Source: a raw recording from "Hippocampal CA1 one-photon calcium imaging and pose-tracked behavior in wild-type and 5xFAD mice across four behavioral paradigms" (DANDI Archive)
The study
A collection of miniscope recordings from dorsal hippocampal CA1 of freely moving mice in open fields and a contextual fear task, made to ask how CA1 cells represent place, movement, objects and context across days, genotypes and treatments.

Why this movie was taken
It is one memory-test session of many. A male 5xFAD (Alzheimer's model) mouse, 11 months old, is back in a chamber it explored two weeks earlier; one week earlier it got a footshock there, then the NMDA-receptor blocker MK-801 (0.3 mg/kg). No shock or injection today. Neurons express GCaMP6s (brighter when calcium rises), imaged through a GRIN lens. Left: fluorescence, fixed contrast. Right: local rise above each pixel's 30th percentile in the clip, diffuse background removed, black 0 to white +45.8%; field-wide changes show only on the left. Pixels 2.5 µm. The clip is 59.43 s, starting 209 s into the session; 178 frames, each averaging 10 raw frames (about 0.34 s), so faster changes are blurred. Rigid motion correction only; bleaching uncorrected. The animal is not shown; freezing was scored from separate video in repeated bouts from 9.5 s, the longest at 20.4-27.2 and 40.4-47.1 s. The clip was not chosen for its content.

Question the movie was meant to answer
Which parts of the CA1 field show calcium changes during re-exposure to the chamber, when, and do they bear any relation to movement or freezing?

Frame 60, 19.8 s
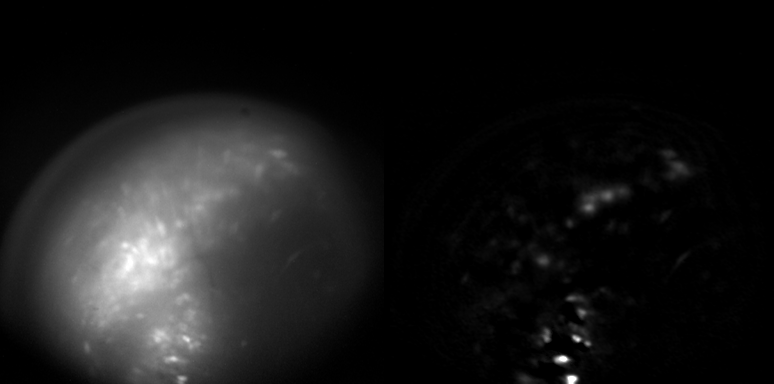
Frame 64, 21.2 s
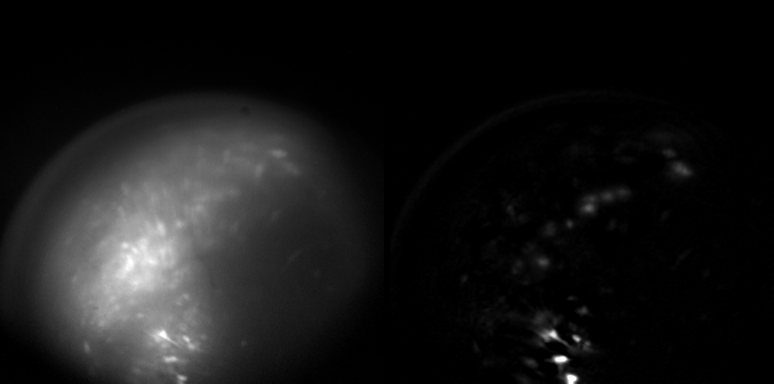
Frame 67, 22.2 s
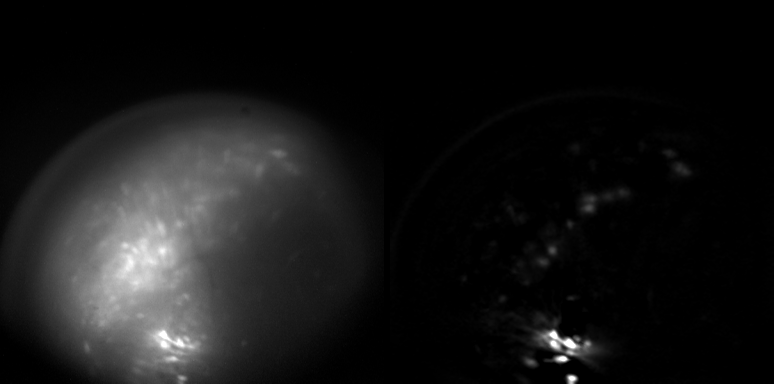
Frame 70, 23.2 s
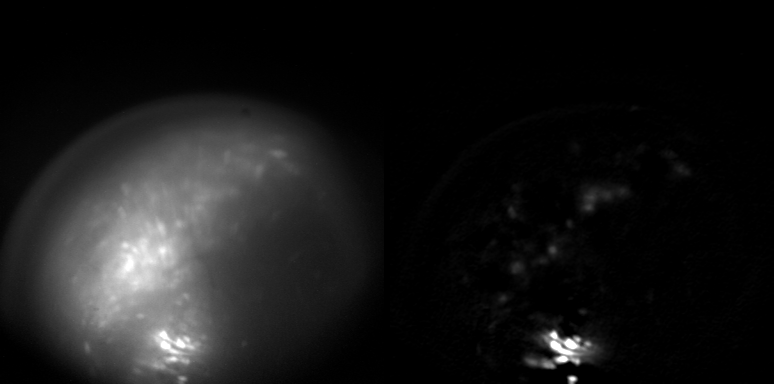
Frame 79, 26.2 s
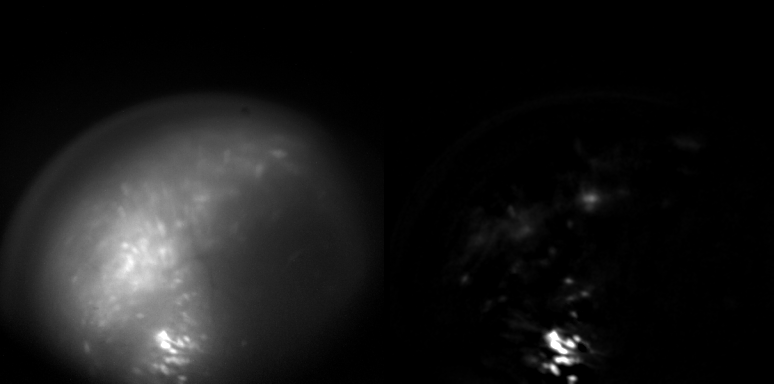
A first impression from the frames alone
Tight-packed CA1 neighbours are recruited stepwise into a burst that outlasts the first cell by several seconds. Frames: one soma with processes lights at 21.2 s, a second by 21.8 s, a third by 22.2 s, more by 23.8 s, and the group winds down by 29.9 s while the rest of the field keeps its own schedule. The same patch surges again at 36.3-37.3, 43.0-45.3 and 57.8-59.4 s. Established: place and context ensembles in CA1 are usually described as scattered rather than as contiguous patches, and amyloid models can show hyperactive neurons and weakened inhibition. Inference: this could be a local disinhibited or amyloid-associated hyperexcitable spot, shared CA3 input, or scattered light that makes one or two cells look like many.

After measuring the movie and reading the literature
Local calcium burst resembles known indicator-linked hippocampal waves
In one small patch of one mouse's hippocampus about nine of 24 neighbouring cells lit up within three seconds and stayed bright for seconds; larger slow bursts appear in three of five other movies, including one from a normal mouse, so a known side effect of virus-delivered calcium indicators is the leading, but untested, explanation.

What cannot be tested comes first: these movies contain no transgenic-indicator or low-titre control, no histology and no electrical recording, so the cause of the burst remains inference.

What is seen is one burst. A triangular neuron near the lower edge of the field brightens at 21.2 s and separate neighbours join over about three seconds, in raw and processed pictures. Of 24 core sources, 12 have a detected onset but only 9 gain 30% or more of their own range. Crowding is significant in 3 s and 4 s windows for a core picked after the fact, not in 2 s windows and not for all 40 sources. Shifting the same cells in time gives a contiguous burst as large in none of 100 trials, but the margin is narrow, 72 against 70 um. The title's claim that the burst outlasts its first cell fails: that cell has an 8 s half-decay. Later surges mostly use other cells.

Could processing have made it? The sequence is in the raw panel; residual motion is at most 0.3 px. Ten-frame averaging hides order finer than 0.34 s but cannot create a three-second sequence. One-photon projection mixes depths and spreads light, so cell counts are approximate; the measured halo of the first cell is small. Clipping distorts peaks. A one-minute excerpt cannot give a rate.

The other movies matter more. Larger slow bursts occur in 3 of 5: the same mouse in a later open field, at or just beside this patch, another 5xFAD mouse, and 1 of 2 wild-type mice. One 5xFAD mouse has none and the second wild-type mouse only a marginal one. Amyloid is therefore not needed, though an effect on frequency cannot be excluded.

The nearest paper I opened describes aberrant CA1 microwaves after AAV indicator delivery: confined, slow, plateau-like, recruiting neighbours, in wild-type and disease mice (PMC11265795). This dataset used a comparable titre. The fit is imperfect: CAG promoter, smaller and nominally faster, discrete cells, radial order (rho 0.61) without planar travel (R2 0.10). I give about 50% to a microwave-like event here, 30% to ordinary local coactivity seen through a slow indicator, and 10% to a freezing-linked ensemble, for which the only support is a post-hoc test on three bouts against a null overall effect. What is new is only candidate cases in freely moving miniscope data. Analyses of synchrony or genotype in this dataset should screen for such bursts.

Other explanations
1. Ordinary CA1 coactivity in the best-focused patch seen through slow GCaMP6s, partly by chance: about 30%. For: whole-patch crowding p=0.2-0.8, not outstanding in the field scan, different members at later surges. Against: core p=0.009 (post hoc), shifted-cell burst size p=0.01, much larger burst at or beside the patch in a later session.
2. Freezing-linked ensemble or shared input: about 10%. For: 30 core onsets in the 4 s after 3 bouts of 3 s or more against a shifted mean of 16.8, fraction 0.022. Against: 3 bouts, post hoc; overall core freeze/non-freeze ratio 1.10 (61st percentile); field-wide ratio 0.68; the larger burst of the same mouse is outside the fear task.
3. Amyloid-linked hyperexcitability or disinhibition as sole cause: about 5-10%. For: 11-month 5xFAD. Against: 1 of 2 wild-type mice has a large burst and 1 of 3 5xFAD mice has none. An effect on rate cannot be tested with five mice; no histology.
4. Scattered light from one or two cells: under 5% for the whole burst, though spill may add a few to the count.
5. Motion, focus or splice: under 2%.

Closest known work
PMC11265795 (opened), nearest: aberrant hippocampal Ca2+ microwaves after AAV-synapsin indicators. Same: CA1, viral GCaMP6s at about 1e13 vg/ml, neighbours recruited over seconds, plateau-like, wild-type and disease models (3 of 6 APPswe/PS1dE9 mice), with a warning against reading them as pathology. Differs: two-photon, synapsin promoter, 200-300 um, 5-25 um/s. Left as new: only candidate cases in freely moving one-photon recordings with a CAG vector, in 5xFAD and wild-type mice, at or beside one focus in two sessions of one mouse.
PMC12933062 (opened): no local clustering of CA1 place tuning with two-photon imaging; concerns tuning, not bursts.
PMC12405281 (opened): one-photon CA1 in fear-conditioned 5xFAD mice, network-spike measures; no local burst in the passages read. Cites Busche 2008 on hyperactive neurons near plaques, not opened.
PMC10998915 (not opened, abstract): GCaMP6s expression in dentate gyrus can cause seizures.

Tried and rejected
One cell's scattered light as the whole burst. Motion. Fixed recruitment sequence: members differ between surges. Planar wave from cell onsets: R2 0.10, p=0.57. More activity in freezing overall: no. 5xFAD-only: wild-type F34 has a burst. Not used: wild-type patch at 0.3-1.0 s, at the clip edge; speeds of F06's first burst and F34 (227 and 152 um/s), too few frames or no gradient; dark hollow centres in F06 and the open field, because the left panel is clipped there. The tile-shuffle null cuts up single cells' light and so is lenient; the shifted-cell null is stricter and was run only on the main movie. The main movie fails the +30% size limit in a check and only just reaches it with coarser binning in a check (87 um), where the component starts at 13.8 s, before the burst.

